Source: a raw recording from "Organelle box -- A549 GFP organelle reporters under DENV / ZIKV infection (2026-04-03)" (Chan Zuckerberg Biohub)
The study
Live human A549 lung adenocarcinoma cells, each well carrying one GFP-tagged organelle marker, were filmed on a spinning-disk confocal without virus (two replicate wells) or after adding dengue or Zika virus.

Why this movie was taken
It is one field of the uninfected control, well A3, in a collection that allows organelle markers to be compared with and without infection. No virus was added here. Left: GFP-tagged PNPLA2, a marker for lipid droplets, as a maximum projection that may not span the cells' whole depth; shown reduced in size, with gamma 0.7 and fixed contrast, so the brightest parts can saturate. Right: label-free phase, one plane, reconstructed from brightfield. Both panels show the same field; 0.352 µm per pixel. There are only 4 frames, at 0, 6, 12 and 18 h after the first, so cells can move, divide or detach unseen between frames. In the infected wells filming began a few hours after virus was added. Bleaching, drift and focus are not corrected. Fields of one well may overlap and are not independent replicates. The field was not chosen for what it shows.

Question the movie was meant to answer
Without virus, what do the PNPLA2 signal and the cells look like over 18 h, and does anything change?

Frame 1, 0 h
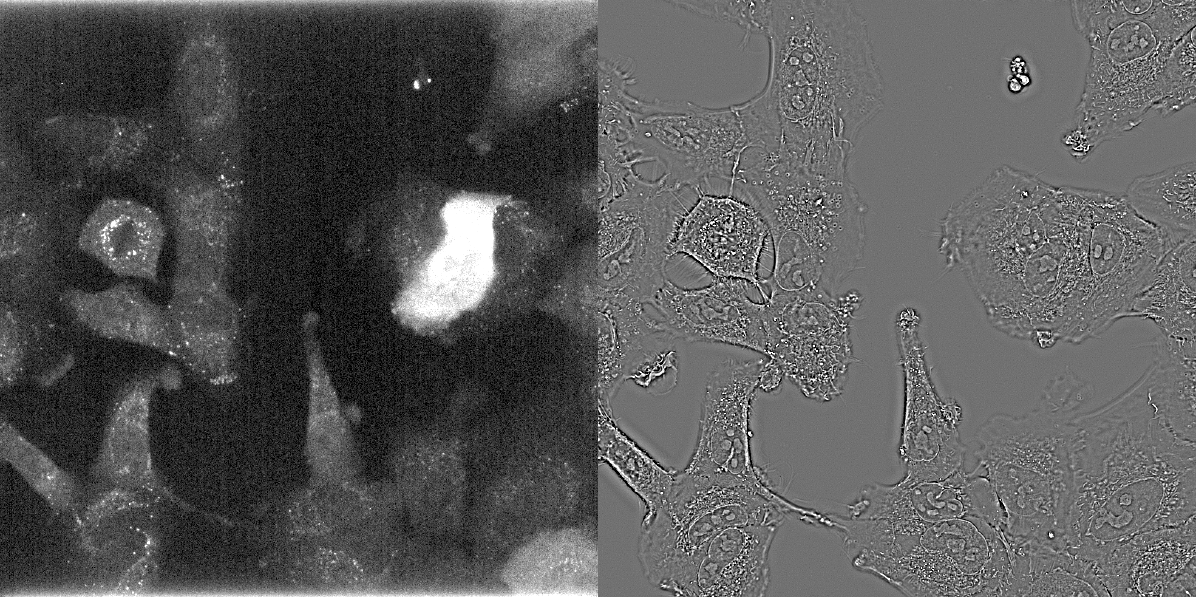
These A549 cells store surplus fatty acid as triglyceride in lipid droplets, which bud from the ER, and PNPLA2 (ATGL) on the droplet surface cuts the first fatty acid from each triglyceride to supply membranes or mitochondria. In other work, ABHD5 activates the lipase, G0S2 inhibits it, and part of its pool lies off the droplets (PMC7316345), so the tag reports where the enzyme is rather than how much fat is stored or burned. Dengue virus is known to draw on droplet lipid, largely through autophagy (PMC3185800), so this virus-free field shows how far enzyme and cells vary unprovoked.

The culture is subconfluent, with about 30% of the substrate bare: most cells are spread flat, with intact nuclei and distinct nucleoli, and thin processes and ruffled margins border open substrate where they could migrate. Most cells hold a faint diffuse PNPLA2 pool plus small puncta, probably enzyme on droplets. In one compact, partly retracted cell the puncta ring a dark nucleus, so it is probably in interphase, perhaps loosening its adhesions or preparing to divide. Tagged-protein level probably differs between cells. One cell in an isolated cluster saturates, hiding any droplets, beside dim neighbours. A less bright cell cut by the lower edge still shows puncta, so strong expression does not by itself exclude droplet association. The small bright bodies on bare substrate are probably remnants of a dead cell.

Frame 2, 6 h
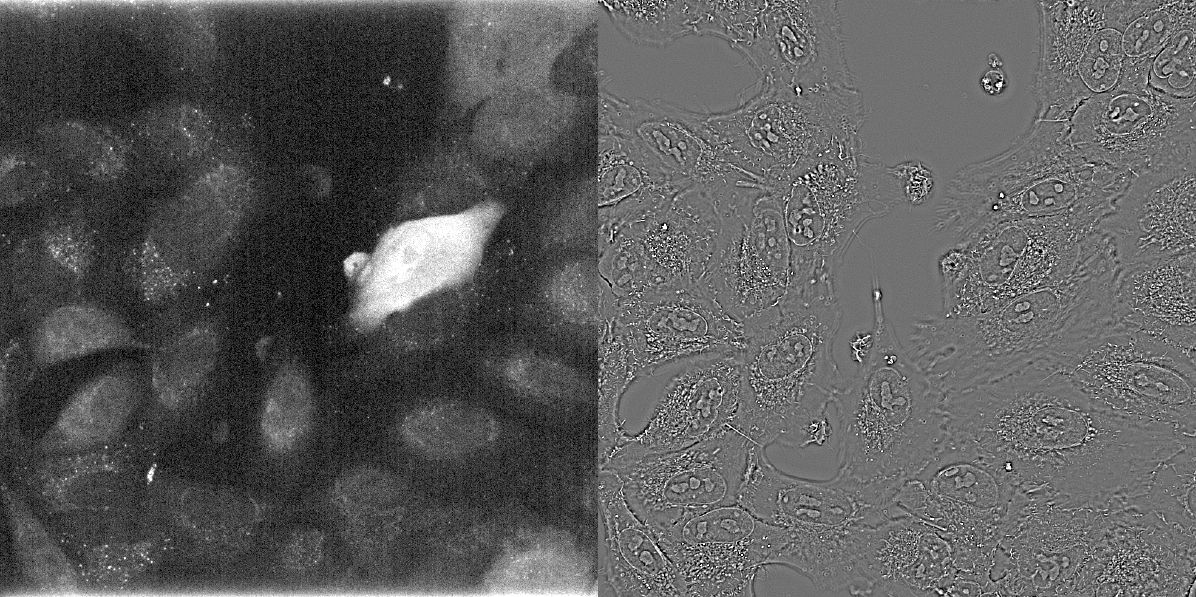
The uninfected cells have rearranged and covered more of the substrate: lamellae now extend into the formerly open centre, and more nuclei are in the field. Actin-driven spreading and migration would explain this; unseen divisions may have added cells, but no mitotic figure is visible here. The compact cell can no longer be identified with confidence, so whether it spread, moved or divided is open.

The strongest PNPLA2 expresser has probably straightened from a bent shape into a spindle with two tapered ends, consistent with new adhesion and traction. Its signal saturates less, perhaps because it is flatter or bleached, and looks mostly smooth, with nucleoli faintly darker. This suggests much of its tagged lipase lies off droplets, probably because expression exceeds the available droplet surface. The rounded, similarly bright body at its edge is probably a bleb or fragment of this cell.

Dimmer cells still combine diffuse enzyme with puncta, conspicuous in some and sparse in others, so droplet association varies without virus.

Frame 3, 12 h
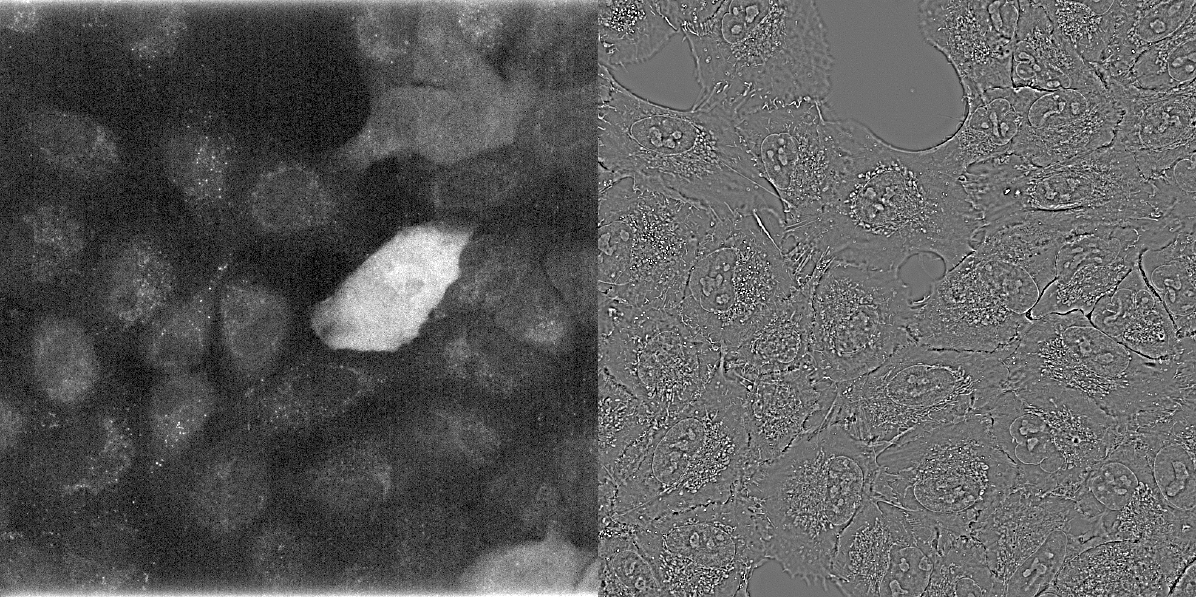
The uninfected cells are approaching confluence. Neighbours now meet across most of the former central opening, leaving a small hole and a larger gap with a smooth, concave margin. Spreading and migration probably closed the space. Unseen divisions could have contributed, but no mitotic figure is visible. The rounded bodies on the open substrate are gone, perhaps detached, displaced or engulfed.

The strongest PNPLA2 expresser has broadened and lost much of its taper, probably by extending its margin and adhesions. The attached body is gone, through either retraction of a bleb or loss of a fragment. Its signal saturates less, and the nuclear region appears at least as bright as the cytoplasm around a darker nucleolus. That supports a large off-droplet pool, possibly including tagged fragments inside the nucleus, though cell thickness may contribute.

One spread cell beside the remaining gap has a dense perinuclear ring of phase granules but only faint PNPLA2 puncta, so many granules may be other organelles or droplets with little tagged lipase.

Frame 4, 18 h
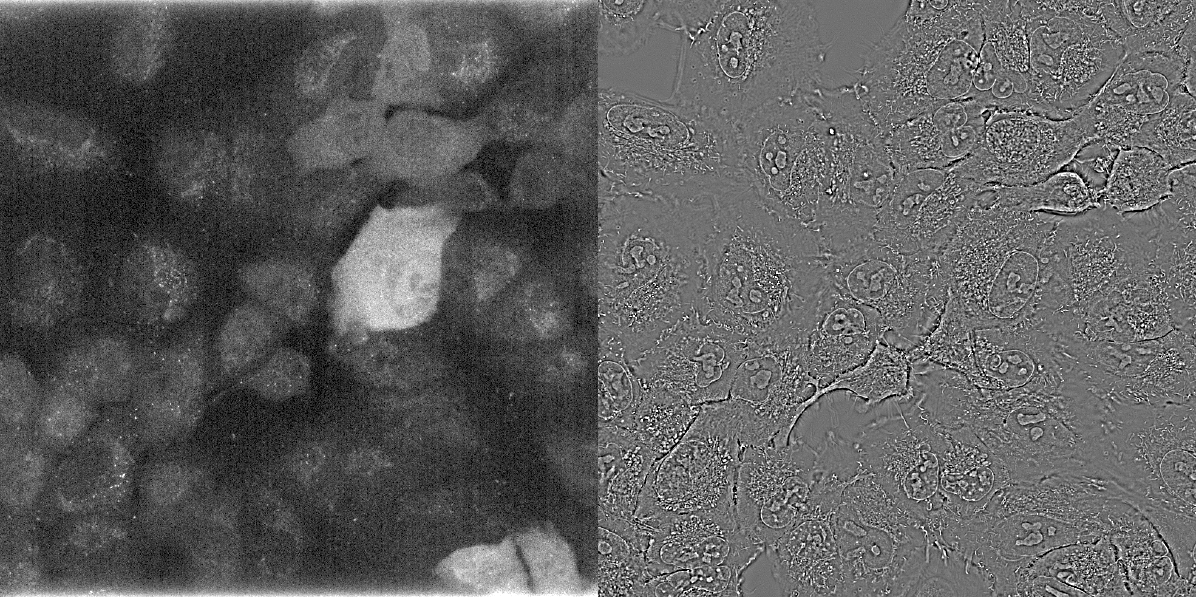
The uninfected layer keeps closing and rearranging as cells pull on one another. The larger gap has shrunk to about a third of its 12 h area in the field and lost its smooth, concave margin, probably because neighbours advanced. Lower in the centre, a compact, dim PNPLA2 cell with thin, taut processes borders a newly thinned or opened zone crossed by fine streaks, consistent with local retraction, or respreading after an unseen division. Just beyond that zone, two smaller nuclei touch where one large nucleus lay at 12 h, so a cell has probably divided, unless neighbours moved in. Compact cells with sharp borders also lie elsewhere in the field, but no mitotic figure is visible.

The strongest expresser has become shorter, broader and more polygonal and is about 15% dimmer. Its nucleus now looks little or no brighter than the cytoplasm, weakening the 12 h hint of enrichment, although dark nucleoli still suggest some nucleoplasmic signal. At the lower edge, two bright cells abut. They may have moved in or divided unseen, since two bright areas were already near there at 12 h.

Puncta persist in several dim cells, but conspicuous ones are sparser: about 4 per 1,000 µm² of dim-cell area, against 6 at 12 h and 10 at 0 h. The diffuse signal does not dim, but bleaching could account for much of this, so the decline does not show enzyme leaving droplets.

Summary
A549 cells store fatty acid as triglyceride in lipid droplets. In other work, PNPLA2 begins its breakdown at the droplet surface, controlled partly by ABHD5 and G0S2 (PMC7316345). Here the tag shows enzyme location, not lipolysis.

At 0 h the culture was subconfluent, and most cells combined a dim diffuse PNPLA2 pool with puncta, probably enzyme on droplets. The puncta were clearest around the nucleus of one compact cell. By 6 h cells had spread into the open centre and more nuclei were in the field. By 12 h most neighbours touched, leaving a few gaps. By 18 h the larger gap had shrunk and lost its concave margin, while a newly thinned or opened zone bordered a compact, tautly anchored cell. Bare substrate fell from about 30% to 13%, 4% and 2%, and visible nuclei rose from about 27 to the mid-40s. Actin-driven spreading and migration probably drove the closure. Divisions between frames probably added cells: at 18 h two touching nuclei lay where one large nucleus had been.

The strongest expresser went from bent (0 h) to spindle-shaped (6 h), then to broad and polygonal (12–18 h). It dimmed but stayed mostly smooth, consistent with a large off-droplet pool.

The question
The movie answers it partly. Without virus, PNPLA2 appears as diffuse signal plus puncta in many dim cells and as mostly smooth signal in the strongest expresser; all four frames show this variation. Cell density, contacts and shapes change clearly between 0 and 12 h, and rearrangement continues at 18 h. Conspicuous puncta become sparser, from about 10 to 4 per 1,000 µm² of dim-cell area, while diffuse signal in those cells does not dim. Their density also falls in two other uninfected fields, one from the second well, so the trend needs no virus. Up to 12 h it mostly reflects growing covered area; from 12 to 18 h their number also falls. Bleaching could explain much of that, since the strongest expresser dims too, so movement of PNPLA2 off droplets is not shown. No general rounding or loss of cells is seen. Six-hour gaps prevent tracking most cells. One field cannot represent the well, and no infected cells are shown. Any infected comparison should be time-matched and allow for rising density and sparser puncta.

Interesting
1. The strongest expresser looks smooth, while puncta stand out in dim cells. Tagged enzyme may exceed available droplet surface, or glare may hide puncta. Expression level is not the whole answer, since a less bright cell at the lower edge showed puncta at 0 and 6 h. Moderate confidence. Stain neutral lipid, image without saturation, and load cells with oleate: new droplets should recruit more enzyme.

2. In the strongest expresser, dark nucleoli sit within nuclear-region signal from 6 to 18 h. That signal was about 9% above the cytoplasm at 12 h and nearly equal to it at 18 h. Tagged protein or cleaved GFP may be in the nucleoplasm, though cytoplasm above or below could contribute. Low to moderate confidence. Use optical sections with a nuclear dye, and a GFP blot for fragments.

3. Similarly bright cells adjoin one another: a moderately bright patch near the top of the field, present from 0 h and larger in each later frame, and a pair at the lower edge at 18 h. Daughters may inherit similar expression, or like cells may simply have met. Low confidence. Track lineages at 10-minute intervals and compare sister with unrelated neighbour intensities.

